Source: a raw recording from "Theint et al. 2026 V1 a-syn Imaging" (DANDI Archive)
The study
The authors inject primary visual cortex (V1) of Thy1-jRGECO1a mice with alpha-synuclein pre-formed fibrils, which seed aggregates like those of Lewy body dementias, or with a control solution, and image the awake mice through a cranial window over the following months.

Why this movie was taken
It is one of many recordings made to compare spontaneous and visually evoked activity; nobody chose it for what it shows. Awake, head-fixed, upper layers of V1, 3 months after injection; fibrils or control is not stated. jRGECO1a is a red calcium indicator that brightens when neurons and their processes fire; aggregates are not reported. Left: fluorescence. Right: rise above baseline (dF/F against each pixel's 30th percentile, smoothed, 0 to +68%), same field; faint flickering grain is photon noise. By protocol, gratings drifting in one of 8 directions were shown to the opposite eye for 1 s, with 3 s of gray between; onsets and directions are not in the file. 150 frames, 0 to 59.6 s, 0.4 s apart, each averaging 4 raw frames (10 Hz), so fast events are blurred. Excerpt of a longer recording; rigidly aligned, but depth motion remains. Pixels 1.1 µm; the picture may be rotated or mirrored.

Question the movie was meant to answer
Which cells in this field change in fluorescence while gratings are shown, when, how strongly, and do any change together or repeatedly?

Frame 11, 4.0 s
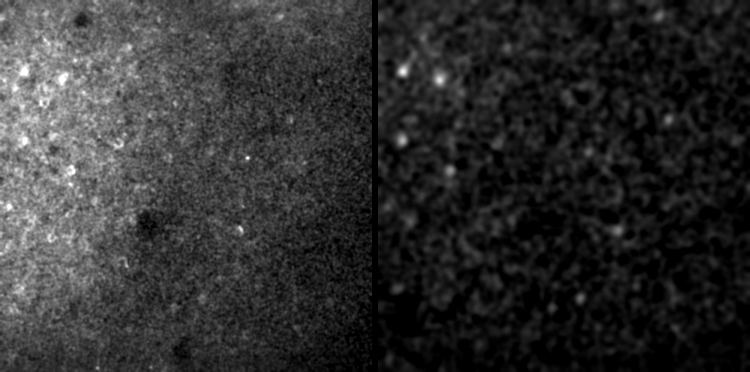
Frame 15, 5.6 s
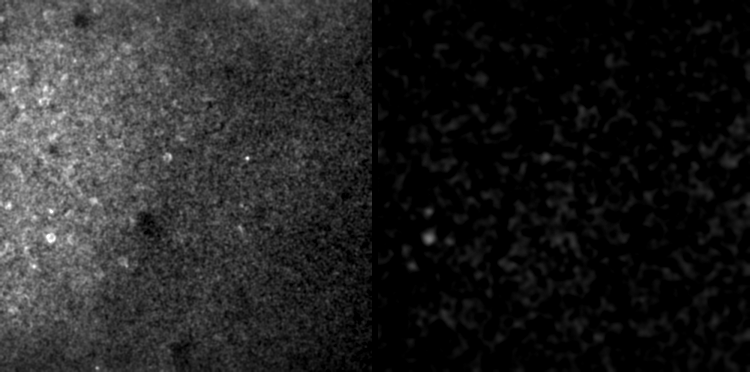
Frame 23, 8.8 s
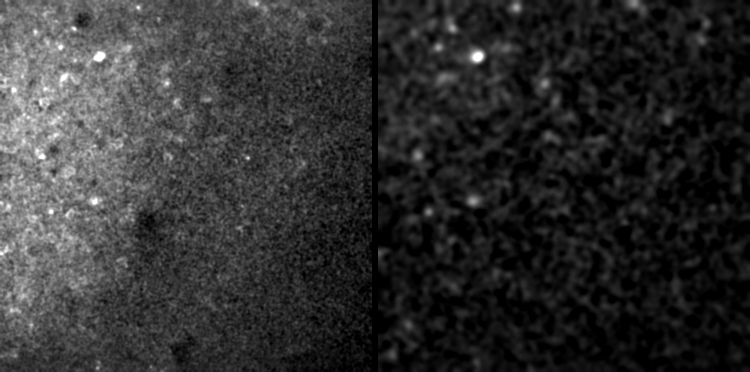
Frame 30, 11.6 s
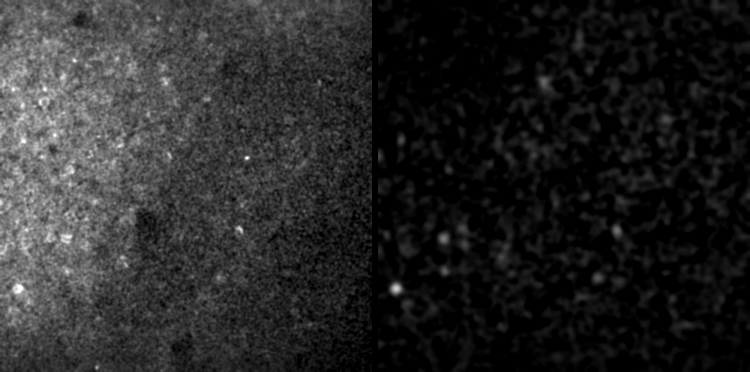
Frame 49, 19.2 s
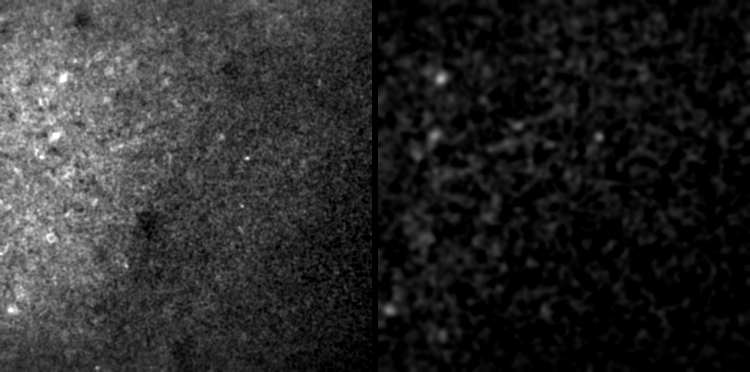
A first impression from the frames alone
An undescribed three-cell ensemble is active together near the start and again near the end, but not in the sampled middle. In the sampled frames the same three sites are raised together at 3.2, 6.8, 52.4 and 59.6 s. The isolated member is clear at 3.2 and 6.8 s and weak at 52.4 and 59.6 s; at 8.4 s the upper soma and the isolated soma are raised again. In the sampled frames from 10 to 51 s members appear singly, such as the upper soma at 19.2 s and the lower one at 25.2 s, but the trio does not. The notes follow these cells separately. Inference: they may share an input (common tuning, arousal state or recurrent coupling) that was present early, lapsed for about 40 s and came back. The co-activations lie between phases 2.8 and 0.4 s of the 4 s cycle, so visual drive may set the timing while a slower state decides whether it works. A focal plane that left and returned is the main alternative.

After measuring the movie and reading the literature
Scattered brain cells brighten together, twice, then later
In one minute of recording from an awake mouse's visual cortex, three scattered nerve cells (and probably two more) brightened together four times, twice in the first 9 seconds and twice after 51 seconds; why they did so, and whether the long gap means anything, is not shown.

First, what is missing: grating onsets, pupil, running, 10 Hz traces and the rest of the 150 s recording are not available, so the cause cannot be tested.

What is seen is as the first reader said. Three cell bodies in mouse visual cortex, two in the bright crowded region and one about 240 µm away, brighten together in four bouts, starting at 2.8, 6.8, 52.0 and about 59.2 s, the last cut by the clip's end. No frame between 8.8 and 51.6 s meets the joint criterion, though a weak staggered near miss occurs at 11.6-12.4 s. Blank tissue patches stay below the isolated cell's rises. A seed map suggests two further members.

Is it more than chance? On frame counts, yes: P=0.0044 with the 4 s rhythm kept, and only 5 of 117,480 trios do as well. But there are just four bouts. Counted as events P is 0.098, and the stretch after 9.6 s loses significance without its final bout (P=0.09) or after removing image-motion signals (P=0.14); the whole-clip excess survives that removal (P=0.005).

The gap is less telling than it looks. The upper cell is active in 28 frames of it and the lower in 10, but the isolated cell in only 4, so about 0.1 triple frame would be expected by chance. Silence of one member explains the missing trio; loss of coordination is not shown.

Focus is an unlikely sole cause: image similarity, the static spot and alignment hardly differ between bouts and the rest. Yet a field-wide image mode follows the upper cell (r 0.57), so movement, biological or optical, may contribute.

Visual timing is doubtful. All four other grating movies rise 0.1-0.5 s into the 4 s recording cycle; this one shows only a weak peak at another phase, no stronger than the black-screen movie's. If stimulus and recording start together (inference), the first two bouts precede the expected response. Against this, the isolated cell's onsets do cluster in the cycle (P=0.026).

One of five other movies, black screen, holds a trio with a similar lapse, but mostly through silence and with a focus correlation. None shows these cells.

My reading: shared internal or behavioural state about 50%, common orientation tuning 25%, chance 15%, depth motion 10%. Coactive groups of this sort are known in awake mouse visual cortex (PMC8376248), so this is an ordinary example. The source paper could not be read, and nothing here bears on synuclein.

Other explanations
1. Shared orientation tuning with random grating order. About 25%. For: bouts one and two start 4.0 s apart; population patterns on the first two trials correlate at 0.50 (129 detected sites, trio included); 4 bouts in 15 trials suits an orientation-tuned group; I onset clustering. Against: weak field locking and early timing; such a gap has P=0.011 for 4 random trials of 15, 0.009 for two per block of eight, 0.028 for five trials. Not excluded.
2. Depth motion. About 10% as sole cause. For: the correlations with image mode and vessel, and the regression result. Against: image-to-median correlation 0.703 in bouts, 0.696 outside (SD 0.013); static spot 108.6 against 105.7 (SD 16); shift at most 0.4 px; blank patches do not rise; U and Lo fire in the gap and I rises to 0.21 at 34.8-35.2 s, so they are in plane.
3. Chance after searching many trios. About 15%. For: only 4 bouts, event P=0.098, P=0.09 without the last. Against: surrogates.
4. The gap itself is chance: four events placed uniformly leave 45 s between two starts with P=0.011, five leave 40 s with P=0.016, but the gap was noticed first and tested after.
5. Fibril pathology: not assessable, treatment not stated.

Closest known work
Nearest: PMC8376248 (opened in part), Perez-Ortega 2021, awake mouse V1 layer 2/3. Same: small scattered coactive groups above circular-shift surrogates, in spontaneous and evoked activity, some stable and some transient. Differs: stability between days; passages read do not describe a 40 s lapse within a session. What is left as new is one example in another mouse line and indicator, with an uncertain lapse.
PMC11015011 (opened in part): ensembles to gratings in 8 random directions in awake V1, orientation selective. Differs: ours is not shown to follow gratings.
PMC8643497 (opened in part): fibril-seeded mice, somatosensory cortex; pair correlations raised during whisking, not at rest. Differs: area, seeding, indicator, treatment known.
PMC11575896 (not opened, abstract): running and shared-gain fluctuations in V1.

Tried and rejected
Fixed grating order with a 32 s cycle: trial similarity at lag 8 was 0.02. Whole-field brightening: trio r 0.13 with field mean. Same field in other movies: no match. A period scan of rises gave no distinctive 4 s peak. My own first claim that coordination lapsed more than firing: withdrawn, since zero triples are expected in the gap anyway. Leave-out of the last bout for 5 cells: P=0.057. Could the processing have made it? Averaging four raw frames blurs order within 0.4 s but would not align separate cells (inference); traces came from the fluorescence panel, not the baseline-divided one; excerpting cut the last bout and sets what counts as start and end; residual depth motion is the one processing route not fully excluded.

